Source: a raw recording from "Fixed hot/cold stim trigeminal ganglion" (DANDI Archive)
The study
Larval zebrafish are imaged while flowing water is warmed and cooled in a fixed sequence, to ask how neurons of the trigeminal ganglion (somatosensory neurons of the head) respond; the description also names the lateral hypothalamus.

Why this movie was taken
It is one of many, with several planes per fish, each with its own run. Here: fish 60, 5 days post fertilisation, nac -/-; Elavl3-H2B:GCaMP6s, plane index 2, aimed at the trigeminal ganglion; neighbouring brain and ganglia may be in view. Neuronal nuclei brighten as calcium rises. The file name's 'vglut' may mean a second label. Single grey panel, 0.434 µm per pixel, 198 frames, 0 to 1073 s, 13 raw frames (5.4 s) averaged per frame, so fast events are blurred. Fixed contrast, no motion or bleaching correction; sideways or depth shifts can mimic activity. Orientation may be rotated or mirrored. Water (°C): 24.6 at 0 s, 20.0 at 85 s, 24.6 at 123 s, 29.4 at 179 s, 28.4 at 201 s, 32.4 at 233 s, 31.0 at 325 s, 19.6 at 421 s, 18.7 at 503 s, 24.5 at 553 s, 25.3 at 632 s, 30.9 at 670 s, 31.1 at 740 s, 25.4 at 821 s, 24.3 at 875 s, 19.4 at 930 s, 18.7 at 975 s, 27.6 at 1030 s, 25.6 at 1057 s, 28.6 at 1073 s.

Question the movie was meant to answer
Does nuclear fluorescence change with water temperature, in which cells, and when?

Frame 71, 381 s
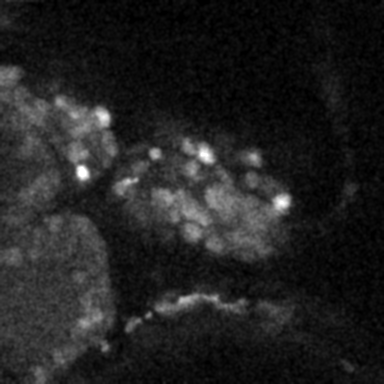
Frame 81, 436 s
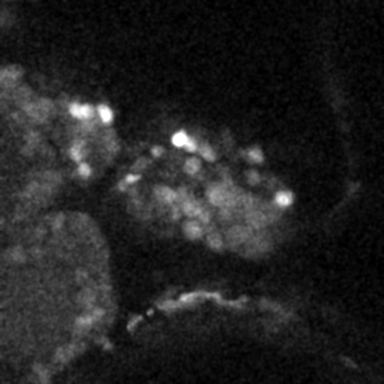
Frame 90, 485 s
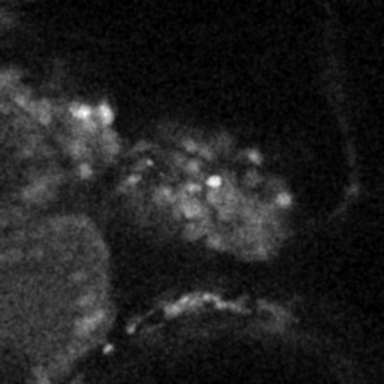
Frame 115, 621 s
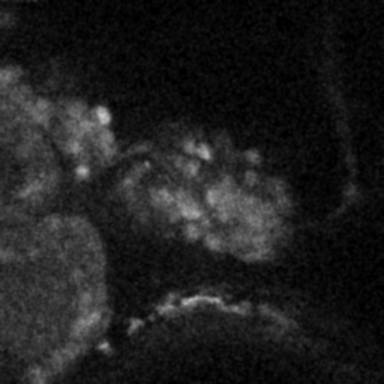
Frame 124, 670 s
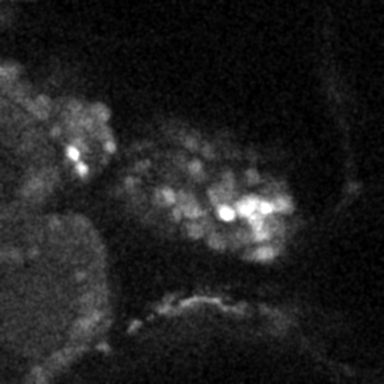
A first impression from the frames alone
A single trigeminal neuron reports relative cooling from a warm baseline and adapts at a plateau. Frames: it climbs from 354 s to intense by 381 to 436 s, slowly weakens in sustained cold and is lost by 528 s. It climbs again from 752 s and is intense at 817 s when water is still near 25 °C, then fades to 882 s as temperature levels, and partly returns in the last cooling. At similar 25 °C reached by warming (550 to 621 s) it is dim. Inference: its output depends on direction and history, as in an adapting cooling detector, not on absolute cold. Channel identity is unknown; TRPM8 is reported absent in zebrafish (PMC4614861, as given in the notes).

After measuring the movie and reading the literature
A head-ganglion nucleus favours cooling over warming
One nerve-cell nucleus at the tip of a larval zebrafish's trigeminal ganglion was bright when the water passed through 25 °C on the way down and dim at 25 °C on the way up, although it also brightened during steady hot water and did not fade in every cold hold.

Limits first. This is one nucleus in one fish under one fixed stimulus order. Its onset shift with starting temperature fails a noise gate in 2 of 4 coolings, and no trigeminal nucleus in 2 other fish passes the same test (0 of 70 ROIs).

What is seen is a strong dependence on direction. The nucleus is above its warmed 25 °C level in 4 of 4 coolings (0.23, 0.44, 0.44, 0.31 against 0.05). At 25 °C it averages 0.35 while cooling and 0.06 while flat or warming, the largest contrast of 96 ROIs. The first reader missed the first cooling.

A fixed cold threshold or temperature band does not describe this (R² 0.14-0.15). Smoothed cooling rate (0.70) or a reference that adapts within about half a minute (0.77) does better and carries over between halves. I had taken half-rises after a 2.5-3.5 °C fall from 24 and 31 °C starts as the best evidence for a relative code. Only the two from 31 °C survive the gate. The pattern is cleaner in a medial nucleus of plane 0, with 4 of 4 coolings at 3.2-3.6 °C, which is outside the ganglion. Similar ramp speeds mean a fall of 3 °C cannot be told from about 30-65 s of cooling.

Adaptation is partial: the signal declines in 2 of 3 holds and rises in the last cold hold. It is also active on 2 of 2 steady 31 °C plateaus, and slow warm history improves the fit to 0.85. This may be a late warm response of one neuron, or a second nucleus stacked in depth: plane 3 shows an elongated, heat-active nucleus here.

Focus drift is the main technical threat. Depth correlates with the trace (r = 0.52), and one motion regression removes most of the contrast, though its regressors carry temperature. Depth-matched frames that differ fourfold or more, and same-direction changes in planes 0 and 3, argue against drift as the cause. Averaging over 5.4 s and display scaling cannot create minute-long differences.

Direction-dependent cooling nuclei occur in the medial cluster or brain in 5 of 5 opened movies, but in the ganglion only in this fish. The record reports no result. The nearest paper I opened describes slow cooling-responsive cells in the larval zebrafish forebrain and did not cover the trigeminal ganglion well. TRPM8 is reported absent from zebrafish, but channel, firing and receptor adaptation are untested. I judge this a modest new case of a known kind.

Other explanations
1. Fixed absolute-cold tuning. Against: R² 0.14-0.15, dim at 24-25 °C after warming, bright at 25-28 °C while cooling. For: weak ungated onsets from 24 °C starts leave the low range less certain. About 3%.
2. Depth or sideways shift. For: depth index r = 0.52 with the trace; motion plus static-region components explain 62-83%, though they also carry temperature; best image match of cooling to warmed frames only 0.82-0.85 against about 0.95 for adjacent frames. Against: depth-matched frames differ; planes 0 and 3 change in the same direction. About 7% as main cause; likely scales amplitude.
3. Two stacked nuclei blurred in depth, one cooling-responsive and one heat-active. For: plane 3's nucleus is elongated and heat-active; planes 0 + 3 explain R² 0.55 (0.51 and 0.23 alone); footprints in the first and last cooling match the second less well (0.80, 0.75). Against: quiet-plateau footprint matches the second cooling, r = 0.94. About 30-35% for the hot-plateau part.
4. Slow indicator plus a lag between logged and tissue temperature: shapes decay, but cannot give opposite levels on the long shallow stretches near 25 °C. About 10% as the whole cause.
5. Spillover from the heat cluster: explains spikes at 207-261 and 338 s also seen in the ring, not the cooling responses.
6. Flow, movement or order effects: not testable here.

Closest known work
- Nearest opened: PMC10310322 (passages). Larval zebrafish brain imaging under temperature stimuli; a forebrain cluster is most responsive to cooling over slow timescales. Same: species and change-sensitive cooling responses. Differs: central brain; it says the trigeminal ganglion was not well covered. Left as new: one trigeminal nucleus with a direction-dependent response, also active in steady heat.
- PMC12151342 (opened by keyword): zebrafish temperature and swimming; only reference-list matches.
- PMC8320254 (opened by keyword, no match; opening read): mouse sensory ganglia, cold-sensing neurons few and small. Differs: mouse; no relative-cooling test seen.
- PMC4197096 (not in the collection): known by title only through PMC7468449 (opened by keyword): a dynamic set point for thermal adaptation needing regulation of TRPM8.
- PMC4614861 (opened): TRPM8 absent from the zebrafish genome; the first reader's note is right.
- Recalled, not opened, so leads only: mammalian cold receptors with dynamic and static phases; mouse spinal cool neurons coding relative fall; zebrafish trigeminal heat ON and OFF cells.

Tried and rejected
- Absolute threshold and band models: rejected.
- Focus drift as sole cause: argued against by depth-matched frames and adjacent planes. Image matching was inconclusive. Regression on motion and static-region components left cool/warm 0.25/0.21, 0.23/0.15, 0.27/0.12, so in the first case almost all of the contrast was removed, by regressors that also carry temperature.
- My earlier claim of a fixed 3 °C fall over a 7 °C range of starts: withdrawn for this nucleus after the noise gate. Falls in other passing nuclei range widely (0.3 to 12 °C), with many coolings failing the gate.
- "A single neuron": not exact. Normalised test passes 5 of 72 ROIs in the main movie, 1 in the ganglion and 4 medial.
- Equal response across planes: at 795-838 s plane 0 0.09, plane 3 0.26, plane 2 0.44.
- Could 13-frame averaging, smoothing, gamma or clipping create it? Averaging blurs only 5.4 s, against differences lasting over 60 s; gamma was undone; clipping lowers peaks. No. The missing motion correction is the only serious processing risk.

